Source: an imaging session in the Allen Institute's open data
# Serotonin axons in motor cortex are active while a mouse licks for water that has not yet come

A thirsty mouse watches, or more likely feels, a water spout creep towards it. For several seconds the serotonin axons in its motor cortex show no change. Then the mouse starts licking at the spout, too early to get anything, and calcium in the axons climbs. When water arrives, the tongue speeds up and the axons wind down. When water fails to arrive, they keep climbing until the spout is taken away.

This pattern came to light partly by accident. The session was meant to teach the mouse to drive the spout with one cortical neuron. In practice the spout moved nearly by itself, and the task became a wait that grew from under four seconds to about nine. That pulled apart three things that usually run together: waiting, trying and drinking. The serotonin axons were most active during the trying. Every measurement below comes from 19 minutes in one mouse.

## The circuit and the task

The upper layers of motor cortex hold excitatory neurons that fire sparsely around movements and their outcomes. Among them run thin axons from the dorsal raphe, a brainstem nucleus that supplies much of the forebrain's serotonin. Other work shows that serotonin can push cortical neurons either way, inhibiting some through 5-HT1A receptors and exciting others through 5-HT2A receptors. What it does therefore depends on which cells listen, and on when it is sent.

Here sender and listeners were imaged together, 174 µm deep in primary motor cortex, in a field half a millimetre wide. Cortical neurons carried a red calcium indicator, and 172 of them were followed. Raphe serotonin neurons carried a green indicator targeted to their axons, which were sampled at 69 sites. Many sites may belong to the same few parent cells. The axonal signal reports calcium, a stand-in for firing, and does not measure serotonin release.

Each trial began with a tone and the spout out of reach. The brighter one chosen neuron glowed, the faster the spout advanced. If it arrived within ten seconds, the next lick released water. Licks registered only on touching the spout, so earlier licks at the air would have been missed. The mouse earned 86 rewards in 100 trials and licked in anticipation from the first, so it evidently knew the routine. In the published version of this task, mice raise the chosen neuron's activity within tens of trials, and its brief bursts move the spout (Daie and colleagues, bioRxiv, 2026).

## The controlling neuron hardly needed to burst

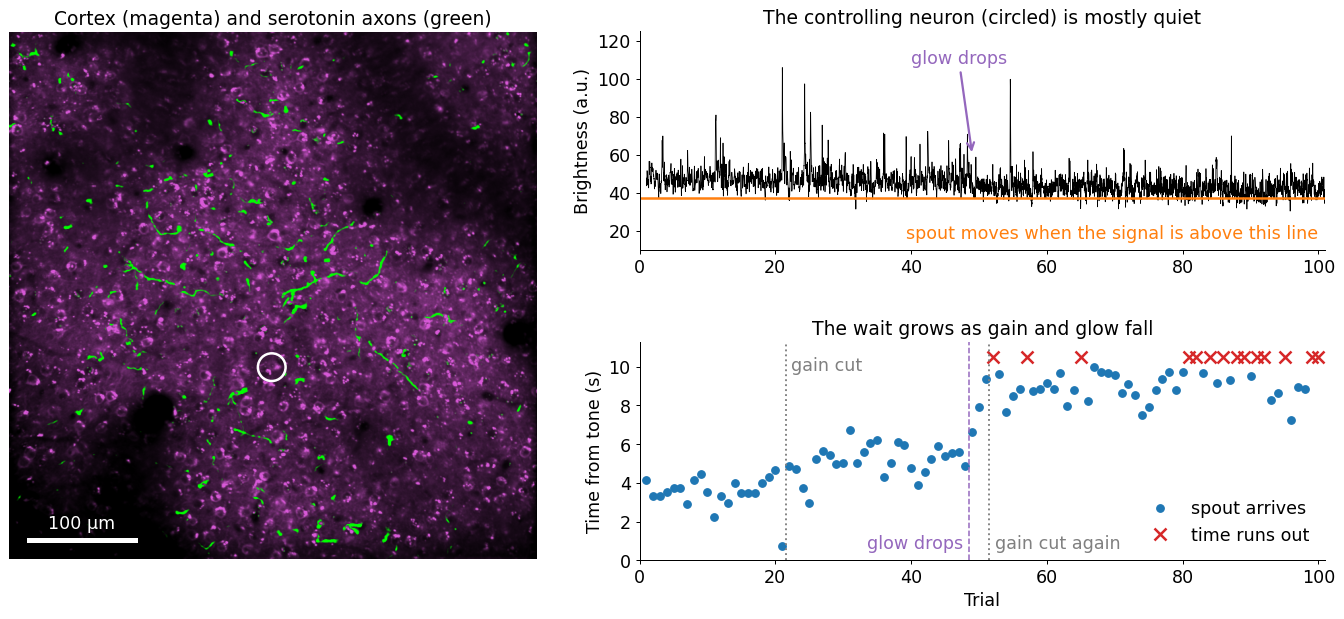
The threshold for moving the spout lay below the chosen neuron's resting brightness. The signal exceeded it 76% of the time that the spout was free to move, although the cell gave only 35 clear calcium transients all session. Those transients supplied about 6% of the drive to the spout. On 68 of the 86 rewarded trials there was none between the tone and the spout's arrival. Weak firing may be hidden in the resting glow, but bursts were not needed.

The wait lengthened in two steps, giving three stages with median travel times of 3.5, 5.1 and 8.8 seconds. The first step followed a cut of about a third in the gain between brightness and speed, at trial 21. The second began with the neuron itself. At trial 49 its resting glow dropped abruptly, halving its margin over threshold, and the spout was already slowing when the gain was cut again at trial 51. Eleven of the 14 failures fell in the last 25 trials.

There was one weak hint of learning. After the first cut, the neuron's transients rose from about two to four per minute, the ninth largest increase among the 172 cells. But the rate fell to about one per minute after the second cut, when bursts would have helped most. Nor did transients favour the period in which they could move the spout: 22 fell there, against 21 expected by chance. A plausible reason is that a reward which comes anyway gives the cortex little to learn from.

## Serotonin axons rise with the attempt to get water

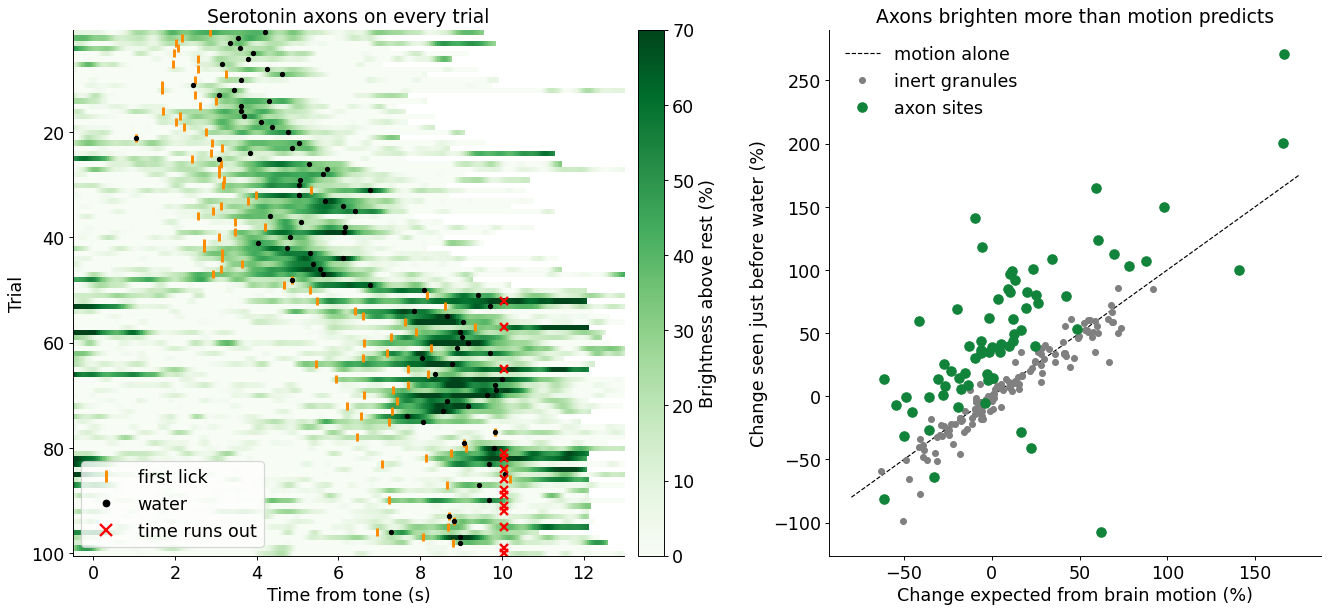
On 74 rewarded trials the mouse licked at least three times before water came. In the last half second before water, the pooled axons were 46 ± 2% brighter than at rest (mean and standard error). They were brighter then than early in the wait on every one of those trials. The two halves of the field rose and fell together, with a correlation of about 0.7, as expected of a broadcast signal or of a few branching axons.

The tone did not excite the axons, and they did not climb steadily through the delay. On the long trials of the last stage they stayed flat from two to five seconds after the tone, the period in which water had come at the start of the session. Their rise moved with the first lick, which slid from 2.2 to 3.1 to 7.2 seconds as the spout slowed. Among long trials, the start of the rise varied by 0.6 seconds relative to the first lick, against 1.1 seconds relative to the tone. The axons, like the mouse, probably took their timing from the approaching spout.

The rise grew across the three stages, from 26% to 46% to 60%. This need not mean that longer waits recruit more serotonin. The last step came from a lower resting level, with no higher peak, and order in the session is confounded with delay. Within the last stage, the size of the rise was unrelated to the length of the wait (rank correlation 0.07) but did follow how long the mouse had been licking (0.51).

Licking shifts the brain, and a thin axon can brighten just by moving into focus. The tissue offered a control, in hundreds of fluorescent granules, probably age pigment, that should not sense calcium. Single granules did brighten or dim substantially, but together they changed by only about 1%. Each granule's sensitivity to quick jolts predicted its change before water almost exactly (correlation 0.96). The same prediction accounted for at most about a tenth of the pooled axonal rise. With motion allowed for, 46 of the 69 axon sites rose significantly and three fell.

## Water ends the signal, and failure prolongs it

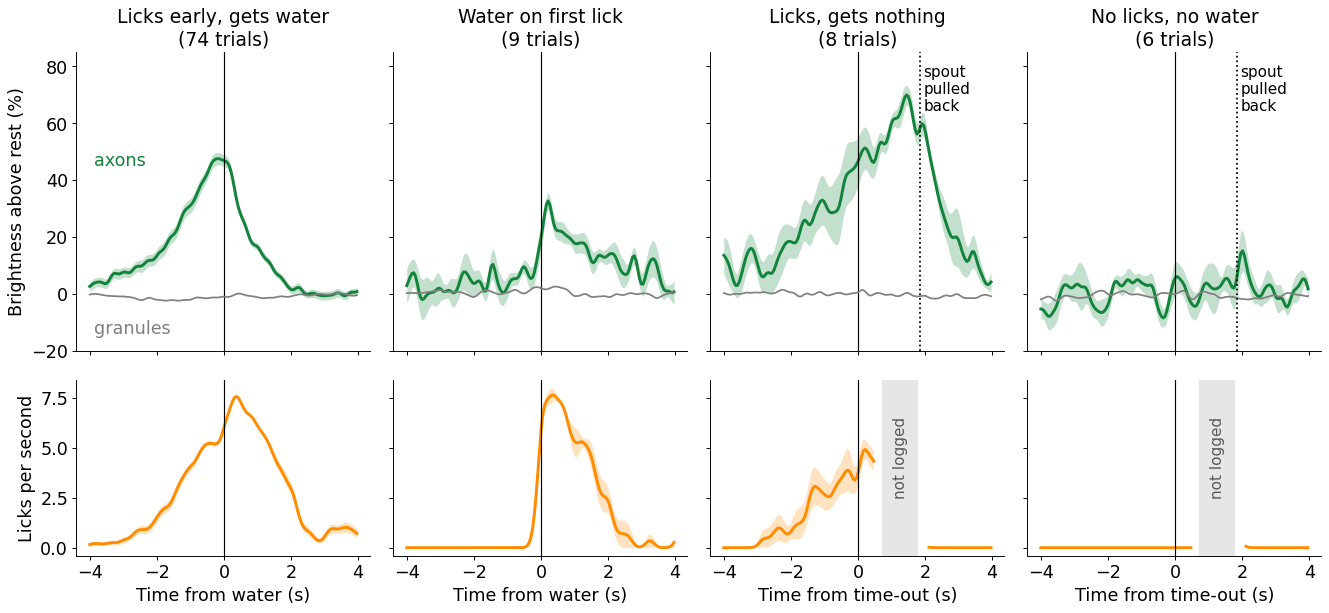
The axons peaked at about the moment of water and had lost half their signal 0.7 seconds later. Licking did the opposite, speeding from 4.7 per second in the second before water to 6.9 in the second after. Between 1 and 1.5 seconds after water, the tongue was still going at 5.5 licks per second while the axons were only 13% above rest. They are not simply counting licks.

On eight trials the mouse licked but time ran out, and the spout stayed in place for almost two more seconds. The axons kept rising. They stood 65% above rest 1 to 1.5 seconds after the time-out, compared with 21% at the same delay after water on long trials. The two sets of trials barely overlapped, if at all. The signal collapsed when the spout was pulled back for the next trial. It is therefore no fixed-length burst, and it seems to last as long as the attempt remains open.

On six other failures, all late in the session, the mouse never licked, and the axons stayed at rest. On two trials the spout arrived and sat within reach for four and six seconds before the mouse took its water. The axons stayed at rest during the first three seconds of those pauses too. Neither elapsed time nor a nearby spout was enough.

One result goes against a pure anticipation signal. On nine trials water came with essentially the first lick, and the axons gave a smaller, brief response, of about 15% to 27% depending on the sites pooled. Starting to lick or receiving water may drive them somewhat, although the brain also jolted hard at that moment.

Recordings in the raphe of freely moving mice found that most serotonin neurons fire steadily during a wait for sucrose and then burst when it arrives (Li and colleagues, Nature Communications, 2016). These axons share the anticipatory activity. They differ in ignoring the passive part of the wait, and in showing no clear extra peak when an anticipated reward comes. The probable mechanism is an excitatory drive to the raphe that accompanies reward seeking and is withdrawn, or overridden by inhibition, when drinking begins.

What that drive represents remains open. It could be the expectation that water is imminent, or it could be physical effort. Brain movement, a rough index of straining, also rose during dry licking, dropped at water and persisted on failures. Its sideways jitter weakened by a third over the session, but its shift in depth did not. Brief jolts without licking raised the axons by only about 7%, which leaves sustained effort as a candidate. Arousal was not measured and could contribute to either.

## Axon sites differ in how quickly they let go

Most of the 13 sites with the clearest rise had lost nearly all of it one to two seconds after water, keeping 13% at most. A minority, two to five depending on which sites are counted, still held 39% to 75%. A site's persistence was reproducible between alternate trials (rank correlation 0.87).

Some raphe cells may go on firing into drinking while others stop, in which case the pooled signal hides a minority that resembles the published reward response. A duller explanation is equally possible: thick stretches of axon may clear calcium more slowly than thin ones. The recording cannot separate the two.

## The cortex changes its cast

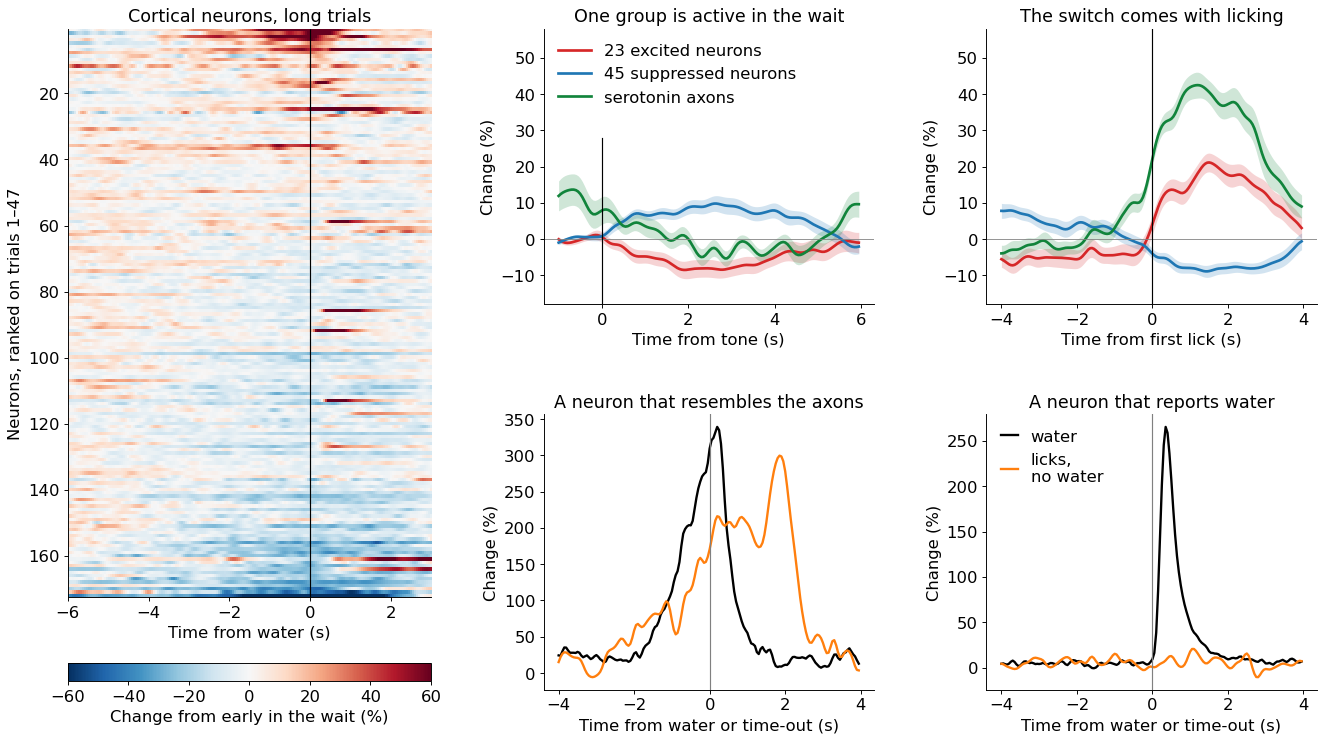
While the axons rose, some cortical neurons dimmed and others brightened. In the last second before water, compared with early in the wait, 62 of the 172 neurons (36%) were suppressed and 27 (16%) were excited. These counts allow for brain motion, which would otherwise have inflated the suppressed group to 91. The typical suppressed cell dimmed by 11% and the typical excited cell brightened by 20%, so the population average hardly moved. The excess of suppression arises largely because many cells are active during the wait. Compared with the second before the tone, the counts were closer, at 30 suppressed and 23 excited.

Discrete transients, which a slow change of focus should not abolish, showed the exchange more starkly. The first 47 trials identified 45 suppressed and 23 excited neurons. On the later trials, the suppressed cells fell from 2.6 transients per minute during the wait to 0.3 just before water. The excited cells rose from 0.6 to 4.2, with five cells supplying nearly nine tenths of those transients. One group of cells was active while the mouse waited, and it fell nearly silent as a much smaller one took over.

These roles survived the near doubling of the wait. Of those 68 early-classified neurons, 61 kept the sign of their response. Across all cells, early and late responses correlated at 0.90, or 0.73 by rank. On long trials neither group switched at the old reward time. Each was then within about 1% of its early-wait level, compared with −15% and +23% just before the actual water. The switch is tied to what the animal is doing, and not to a clock started by the tone. Probably the waiting cells lose their input, or come under local inhibition, as input related to licking excites a small ensemble. Inhibition itself was not observed.

## Serotonin does not arrive ahead of the suppression

It is tempting to join the two observations and say that serotonin arrives and quiets the cortex. The timing gives this no support. On long trials, the suppressed neurons began to fade a few seconds before the first lick, with the axons still at rest. Their final drop reached halfway only 0.1 to 0.2 seconds before the axons were halfway up, too close to order with two different indicators. But a cause should come clearly first, particularly one that acts mostly through slow receptors. Serotonin could still deepen or prolong the suppression, which kept three quarters of its depth one to two seconds after water. Trials with a larger axonal signal tended to have deeper suppression, though the correlation ranged from near zero to −0.4 depending on the baseline used and the allowance for movement.

The excited neurons reached half of their rise at about the same moment as the axons, at the first lick, and their trial-to-trial strength weakly followed that of the axons (0.26). About nine neurons correlated with the axons above 0.3 over the session, the best at 0.68, and four or five ran the opposite way. The best match climbed during dry licking, shut off after water and stayed on through failures. Most probably the raphe and this small cortical ensemble receive a common signal about the attempt. Frontal cortex is known to project to the raphe, so cortex might also help to drive its own serotonin supply, but that is a guess.

## A few neurons report water almost without fail

Large events were rare in most cortical neurons. The median cell gave 0.9 clear transients per minute, and the busiest tenth of cells gave 40% of them. A typical transient nearly tripled the cell's brightness and fell by half in about 0.2 seconds. Only about 22% of neurons gave one in a typical trial. Single spikes were probably missed, and wholly silent cells would not have been counted.

Against this background two neurons, about 290 µm apart, stood out. Each responded to 83 of the 86 rewards. Both reached half height 0.21 seconds after the valve opened and peaked at 0.36 seconds, with average increases of about 470% and 270%. They gave little or nothing to dry licks, to time-outs, or to the spout's arrival on the two trials when the mouse delayed collecting. Their responses held steady from the first stage to the last. Two more neurons responded a little later and less reliably, to 54 and 35 rewards.

So the arrival of water is marked sharply in this patch of cortex by a handful of its own cells, just as the serotonin signal begins to fall. They probably receive input about fluid on the tongue, or take part in the switch from reaching to swallowing. A response to the click of the valve cannot be excluded.

## Long waits uncover a slow swell in the surrounding tissue

Once the wait grew long, a swell appeared in the neuropil, the mesh of cortical dendrites and axons between the cell bodies. It brightened by about 4% over its level before the tone, peaked near three seconds and subsided before licking began. The rise occurred on 47 of the 53 long trials, including trials without licks. It was all but absent on earlier trials, when the mouse was already licking by then. The granules changed by just 0.4% during the swell, which argues against a change in blood absorption or focus. The suppressed neurons rose and fell with it, but the serotonin axons did not take part.

The swell falls near the time when water first used to come, so it could be a trace of the old schedule, though it persisted for some fifty trials. It also coincided with a period when the brain was very still, so the cortex may slip into a resting mode, with more shared activity, when the mouse has nothing to do. Idleness alone does not explain its end: it had largely gone after six seconds even when the mouse had not yet licked.

## What this suggests about serotonin

Stimulating raphe serotonin neurons makes mice wait longer for a reward, which has supported the idea that serotonin promotes patience. It can also make them keep working at a depleting water source (Lottem and colleagues, Nature Communications, 2018), although in another study it did not prolong lever pressing and, if anything, reduced it (Taira and colleagues, Frontiers in Neuroscience, 2024).

In this one mouse, the serotonin input to motor cortex looked more like persistence, or plain effort, than like patience. It was low while the animal sat through a delay that demanded no restraint, high while it tried without success, and ended by either water or the loss of the spout. Such a signal would be well placed to keep an action going, or to mark the cells active during the attempt for later change. Serotonin was not manipulated here, so both functions remain conjecture.

